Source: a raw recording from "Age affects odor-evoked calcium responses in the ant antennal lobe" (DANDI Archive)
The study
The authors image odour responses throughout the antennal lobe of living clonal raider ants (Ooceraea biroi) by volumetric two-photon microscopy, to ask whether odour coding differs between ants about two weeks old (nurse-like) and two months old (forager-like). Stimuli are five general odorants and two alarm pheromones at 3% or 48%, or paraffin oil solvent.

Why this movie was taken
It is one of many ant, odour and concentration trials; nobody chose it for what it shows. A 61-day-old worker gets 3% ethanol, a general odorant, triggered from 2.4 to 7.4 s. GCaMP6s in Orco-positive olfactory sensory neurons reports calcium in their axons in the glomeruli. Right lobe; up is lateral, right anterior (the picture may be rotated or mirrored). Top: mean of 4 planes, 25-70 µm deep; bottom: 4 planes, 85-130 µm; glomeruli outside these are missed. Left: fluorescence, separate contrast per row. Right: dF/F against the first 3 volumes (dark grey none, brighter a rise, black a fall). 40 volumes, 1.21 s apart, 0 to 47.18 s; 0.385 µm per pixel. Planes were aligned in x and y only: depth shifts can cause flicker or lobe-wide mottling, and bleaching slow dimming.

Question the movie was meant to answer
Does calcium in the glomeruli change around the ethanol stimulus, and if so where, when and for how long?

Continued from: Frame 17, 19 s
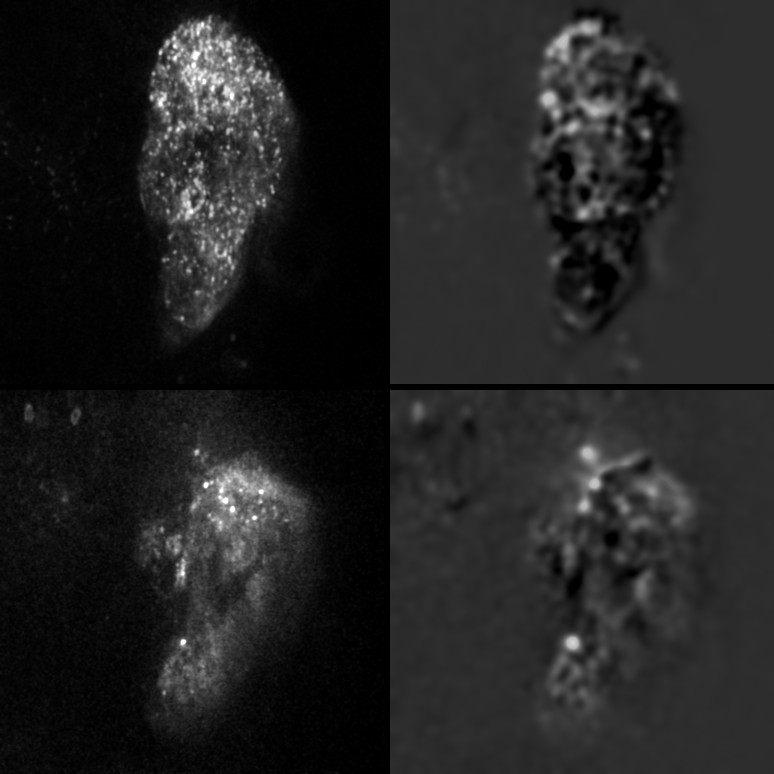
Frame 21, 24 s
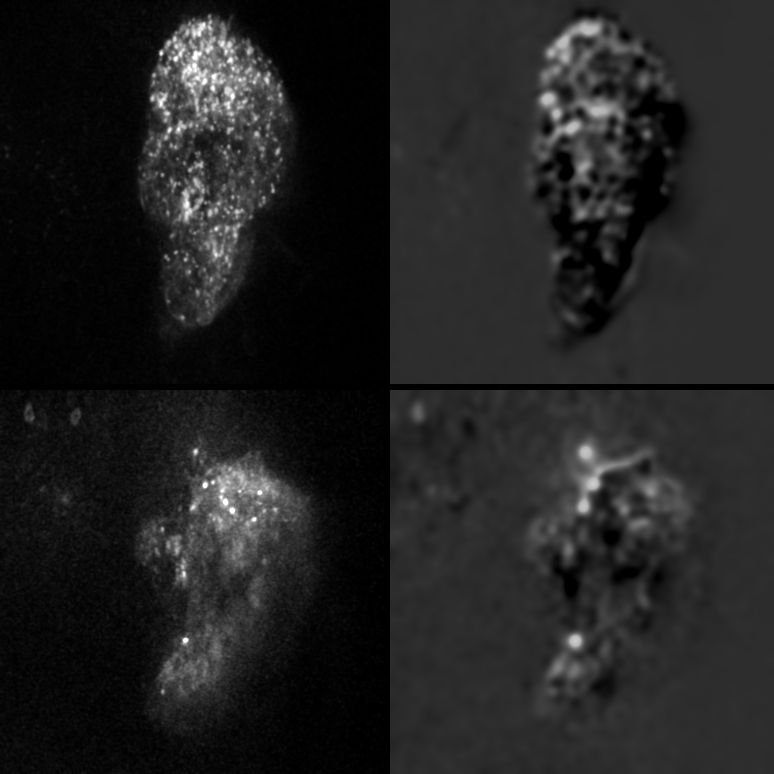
The sensory axons still show no ethanol-timed activity, now nearly 17 s after the odour should have ended. In the deep planes, the oval beside the dark core thins to a faint sliver over 21 to 22 s and does not recover, while the medial lobule dips at 21 s, then strengthens as streaks at 22 and 23 s with a fall at its posterior edge. By 24 s it is a smaller patch with falls on its anterior side. These rearranging shapes again suggest re-sectioning, and the oval and lobule no longer rise together as at 16 and 19 s.

The clearest change is superficial: the anterior fall widens from 22 s and by 24 s runs from the anterior-lateral shoulder almost to the medial tip, as the medial lobe's anterior side draws in. A punctum beyond the tip disappears at 24 s. Bleaching should dim the lobe more evenly, and inhibition should follow glomeruli, so the anterior side has probably tilted out of these planes.

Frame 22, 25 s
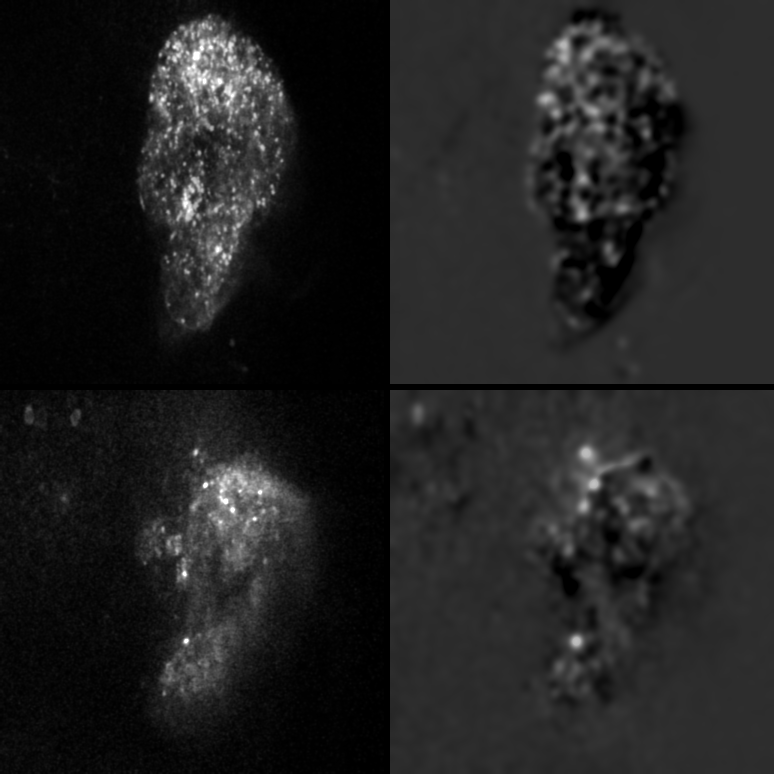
The sensory axons remain without an ethanol-timed response about 18 s after the odour should have ended, and the lobe appears to tilt partly back. Superficially, the anterior fall breaks up and narrows at the shoulder, and the falls inside the medial lobe begin to ease. Meanwhile the strong rise at the lateral end weakens sharply and the thin cap of fall around it, present since early in the trial, thickens. Terminals recovering from inhibition would not explain this exchange between opposite margins, nor the small structures that come into view beyond the medial tip, so movement remains the better account.

The deep medial lobule loses most of its rise in the same volume, leaving weak mottling, while the bright punctum at its lateral end persists, as at 18 s. The faint, smooth band between the lobule and the dark core stays visible but does not strengthen, so nothing there suggests a new burst of firing. The deep planes otherwise change little.

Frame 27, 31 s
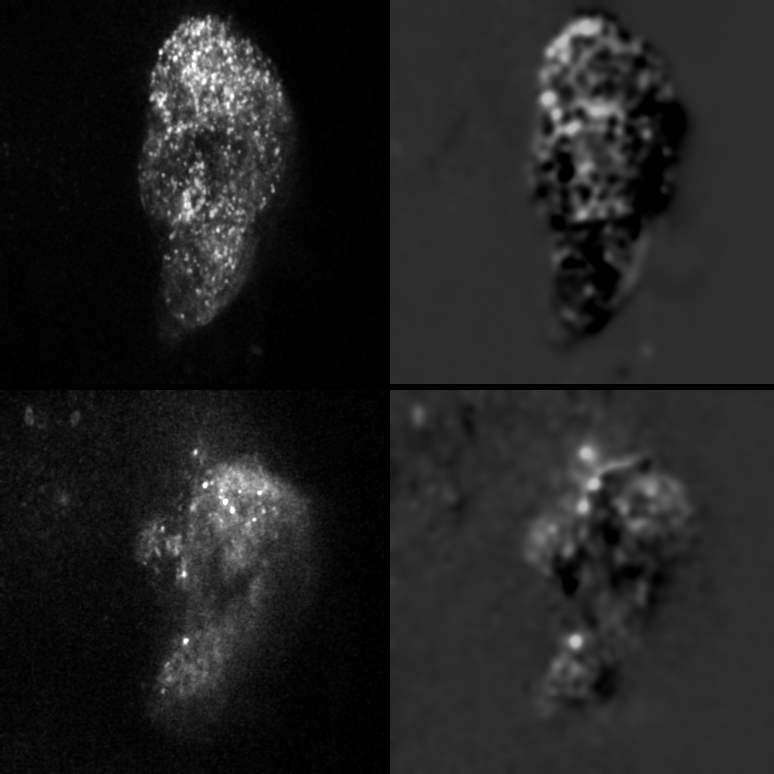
A group of sensory axons brightens slowly, about 24 s after ethanol should have ended and so too late for a direct odour response. In the deep planes, the outer part of the posterior cluster is slightly raised at 28 to 29 s, climbs at 30 s and by 31 s is a rounded, filled patch about 34% above baseline. Its puncta keep their places and pattern as they brighten. This build over several volumes fits GCaMP6s better than the earlier one-volume switches, so spontaneous firing in one or a few neuron types is probable. Developing sensory neurons of this species do fire spontaneously, though that was shown in pupae (PMC13733831). The bright inner strip of the same cluster keeps dimming, but it has done so since about 5 s, so this is probably a separate slow drift.

The medial lobule flares only at 30 s, as the punctum at its lateral end jumps about 1.6 µm laterally, and both drop back by 31 s. The flare is therefore best explained by local displacement. The faint band between it and the dark core is strongest near 29 s, then fades.

Superficially, the lateral end regains its rise, and a thin rise appears along the medial lobe's anterior edge as its outline widens, so renewed tilt continues there.

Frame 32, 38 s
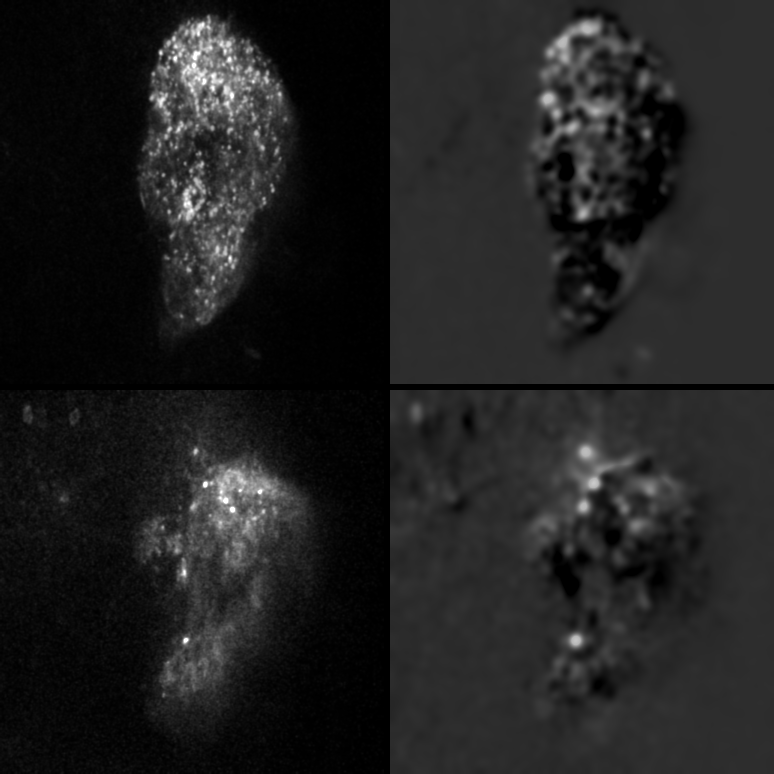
The posterior cluster's sensory axons finish their late rise by about 30 s after ethanol should have ended, far too late to be odour-locked. The cluster stays filled at 33 s, about 34% above baseline, then falls over two volumes to about 13% by 35 s and fades further by 38 s. In raw fluorescence its puncta hold their pattern and dim in place; the small ring with a dim centre left in dF/F reflects which puncta still differ from the early baseline section. A local rise and fall over several volumes, without displacement of nearby puncta, is what GCaMP6s would show if one or a few neuron types fired spontaneously. The fall along the cluster's medial side belongs to the inner strip, which has dimmed since about 5 s. A local deformation of the tissue cannot be excluded.

Elsewhere, re-sectioning remains the better account. The medial lobule flares weakly for one volume at 34 s, with a sharp fall along its anterior side, and drops at 35 s just as the anterior-lateral rim loses much of its rise. The bright puncta persist, so overall bleaching does not explain the loss.

Superficial axons change little, keeping the lateral rise and the anterior and medial falls. The lobe has settled away from its baseline position there.

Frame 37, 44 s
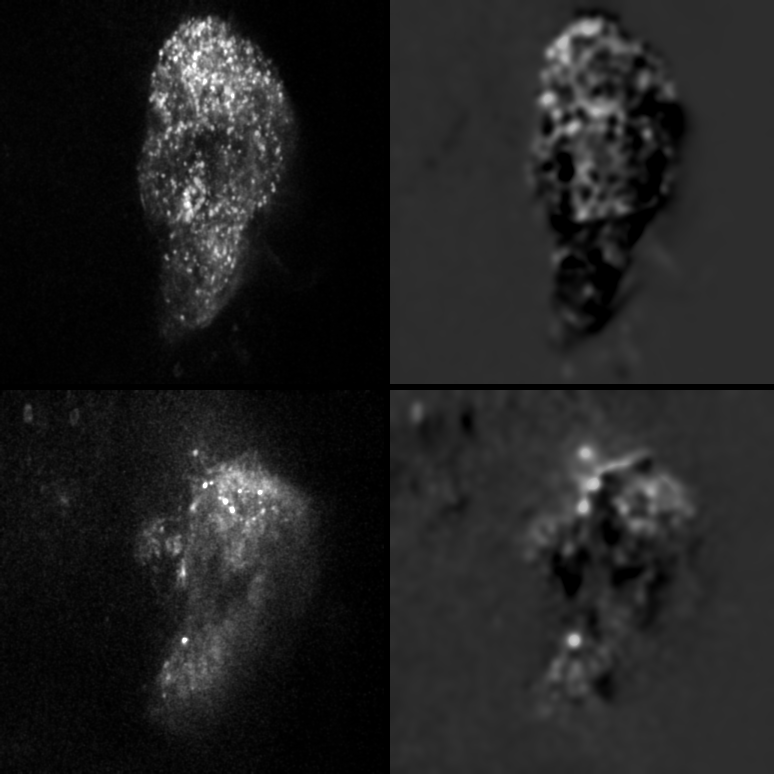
The sensory axons still show no odour-timed calcium, now about 36 s after ethanol should have ended. In the deep planes, the medial lobule flares for one volume at 39 s. At 40 s it weakens while the band just anterior to it brightens, then that band fades too. This repeats the exchange seen at 10 s, again favouring revisited sections over firing in separate neuron types.

The anterior-lateral rim keeps the ring around a dimmer centre that was already recognisable by 34 s, its outer part brightening and dimming from volume to volume between 41 and 44 s. In some other insects, sensory axons fill mainly a glomerulus's outer layer, so this may be a section through one glomerulus. Spontaneous activity there is possible, but it has no clear onset or decay.

The superficial lobe as a whole stays in its settled position. Only its medial part moves: by 42 to 44 s it loses the thin anterior-edge rise, that side draws in, and faint strands appear just beyond it, so small tilts continue there.

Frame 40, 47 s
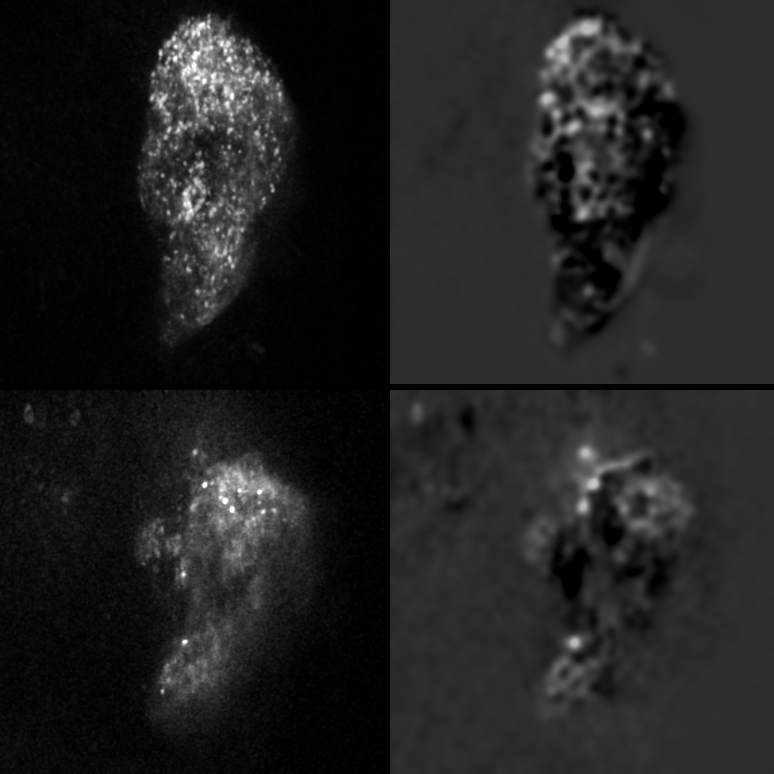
The sensory axons end the trial, about 40 s after ethanol should have ended, without a convincing odour response. In the deep planes, the medial lobule brightens at 46 s with new puncta along its posterior edge, then breaks into a weaker mesh at 47 s. Such a brief, reshaping flare again suggests re-sectioning rather than one terminal field gaining and clearing calcium.

The anterior-lateral ring persists as its centre darkens. Superficially, however, the medial lobe widens anteriorly again and its thin edge rise returns by 47 s. The ring therefore does not simply follow that edge, which weakens the link I drew at 44 s; local deformation or sustained spontaneous activity remains possible.

Overall, no sampled glomerulus shows a rise clearly timed to ethanol. At 3%, ethanol may recruit few or no Orco neurons here, but movement could hide a weak response, and glomeruli outside these planes are untested.

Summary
Orco-positive sensory neurons detect odours in the antenna and carry spikes to the antennal lobe, where an odour is read as a set of active glomeruli. GCaMP6s brightens as calcium enters their axons. In this forager-aged ant, the labelled axons showed no sustained calcium rise timed to weak ethanol. The superficial lobe drifted during the baseline and stimulus, settled by about 8 s, and then kept a nearly fixed dF/F pattern; smaller local shifts continued, especially in the deep planes.

Mixed rises and falls already filled the superficial lobe at 0 s. The deep medial lobule was climbing before the trigger, peaked at 5 s, stayed raised until 8 s, dropped by 10 s, then flared repeatedly without odour. At several of its flares a nearby punctum jumped by 1 to 1.6 µm. A smooth anterior patch appeared at 5 s and had largely gone by 6 s. An oval beside the dark core came and went, notably at 5, 13, 16 and 19 s. The superficial medial lobe lost about 10% of its signal by 6 s and never recovered it. A posterior cluster brightened late, strongest at 31 to 33 s, and faded in place. An anterior-lateral ring was recognisable from about 34 s to the end.

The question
The movie answers only partly. No sampled glomerulus shows a rise that begins after ethanol arrives, lasts through the stimulus and then decays. The best candidate is the deep anterior patch at 5 s, about 28% above baseline, but much of the deep section brightened with it and it was nearly gone at 6 s with odour still on. The oval on its inner side climbed again from 7 s but peaked at 13 s, well after odour, and returned at 16 and 19 s. In a second ethanol trial of the same ant, the matching patch and oval rose by less than 10% at 5 s. The medial lobule began rising too early. The superficial falls accompany outline changes and outlast the odour, so inhibition is not established. A strong, sustained response in well-sampled glomeruli is unlikely; a weak, brief or unsampled one remains possible.

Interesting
1. The outer posterior cluster brightens over several volumes to about 34% above baseline at 31 to 33 s, its puncta keeping their pattern, then fades. It behaves more like calcium than the one-volume flares do, and starts over 20 s after odour, so one or a few neuron types may have fired spontaneously. Confidence is moderate to low. Imaging without odour, with a calcium-insensitive second fluorophore, would separate activity from movement.

2. A fine beaded process lies beyond the posterior edge of the superficial lobe, clearest at 12 to 15 s and nearly invisible at 25 s. It could be a labelled axon running outside the glomeruli, perhaps to another brain region. The beaded shape is fairly clear, its identity uncertain. Tracing GFP-stained axons through fixed brains would test this.

3. Two small ring-like structures lie outside the deep lobe, on its posterior-lateral side. Both brighten from 4 s; one stays bright while the other falls below baseline from about 23 s. Sensory cell bodies sit in the antenna, so these may be autofluorescent tracheae or other cells expressing the reporter, changing as the section drifts. Confidence is low. Imaging ants without GCaMP and staining nuclei would distinguish these.

